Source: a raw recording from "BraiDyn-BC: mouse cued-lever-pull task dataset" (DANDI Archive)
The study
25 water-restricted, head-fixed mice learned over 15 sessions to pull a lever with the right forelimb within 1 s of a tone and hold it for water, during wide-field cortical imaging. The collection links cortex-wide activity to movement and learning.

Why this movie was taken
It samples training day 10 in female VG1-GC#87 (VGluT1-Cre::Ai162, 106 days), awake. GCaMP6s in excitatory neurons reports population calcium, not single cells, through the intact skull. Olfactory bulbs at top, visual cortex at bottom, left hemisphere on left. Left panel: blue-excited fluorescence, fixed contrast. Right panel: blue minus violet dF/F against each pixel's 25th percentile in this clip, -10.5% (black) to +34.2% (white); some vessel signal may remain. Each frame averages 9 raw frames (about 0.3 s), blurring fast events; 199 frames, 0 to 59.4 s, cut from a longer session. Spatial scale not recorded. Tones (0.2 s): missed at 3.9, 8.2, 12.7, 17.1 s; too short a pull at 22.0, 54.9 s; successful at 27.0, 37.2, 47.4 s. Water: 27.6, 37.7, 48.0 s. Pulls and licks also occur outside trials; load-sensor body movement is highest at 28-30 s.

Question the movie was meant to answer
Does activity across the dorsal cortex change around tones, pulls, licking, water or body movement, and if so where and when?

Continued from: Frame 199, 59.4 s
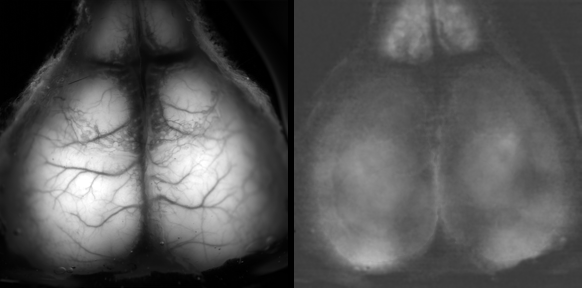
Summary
Excitatory populations across the dorsal cortex, linked by callosal, thalamic and neuromodulatory connections, moved together through mostly bilateral states lasting from under a second to a few seconds. During the four missed trials the mouse registered no licks or pulls and moved little. Broad activation (7.5 s) gave way to a probable whisker circuit, barrel field with medial frontal cortex (11.4, 19.5-20.7 s), and to visual-dominated states (16.8, 21.3 s). At 5.7, 14.1 and most strongly 24.9-25.8 s frontal and anterolateral sensorimotor cortex was active while posterior cortex fell; the last split recovered from front to back by 26.7 s.

Around the first rewarded pull, probable limb/trunk and parietal cortex peaked with body movement (28.5-29.7 s), with no lick contact until 32.4 s. From then a cycle began with each of seven lick bouts, about 3.4-5.5 s apart and all with lever pulling: a broad rise with a midline sinus flare, a somatosensory burst of varying strength, then shutdown, with visual cortex often silent last. Only three bouts accompanied successful or too-short cued pulls. Motion or displaced blood probably inflates the flares, and the blood correction may deepen the troughs.

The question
Yes for movement, no for the tone. All seven lick onsets (32.4, 37.6, 43.1, 47.6, 51.0, 55.0, 58.8 s) coincide with a jump in cortical and sinus signal, whether or not a tone or water came. Frontal cortex rose before licking in three clear cases (32.1, 46.8-47.4, 54.0 s); on average limb cortex peaked about 0.6 s and the olfactory bulbs about 1.5-1.8 s after onset. Anterolateral, probably orofacial, cortex rose with licking but faded before it ended at 48.9 s. Probable forelimb cortex was stronger on the left after pulls at 27.5, 37.6, 51.1 and 55.4 s, but not after those at 32.8, 43.0, 48.0 and 58.7 s; motor cortex showed no left dominance. Tones met rising, falling and high cortical states, so no consistent tone response was isolated, and no effect of water separates from licking. Few trials, 0.3 s averaging and overlapping licks and pulls limit the answer.

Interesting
1. The olfactory bulbs were mostly near baseline during the missed trials and higher after the first reward. They ran opposite to frontal cortex early on, but later rose after each lick bout with a delay of over a second, and both fell together near 36.9 and 42.6 s. Sniffing or arousal after movement could drive this; two resting recordings of the same mouse also show bulb rises around licking or movement. The delay is fairly clear, its cause unknown. Record respiration and compute lagged correlations.

2. Posterior cortex fell below baseline while frontal cortex was active (5.7, 14.1, 24.9 s) with no lick or pull and little body movement. This could be suppression during preparation or a spontaneous state. The drop at 24.9 s is present before blood correction, so I am fairly sure of the split, less of its cause. Test it with face video, a calcium-insensitive fluorophore control and posterior electrode recordings.

3. The missed trials came with quiet behaviour and whisker- and visual-type patterns, whereas later trials came with repeated licking and pulling, often uncued. This may mark a switch from disengagement to rhythmic reward seeking. Confidence is low from one minute. Align lever, pupil and whisker traces across the session, and ask whether the state predicts hits.

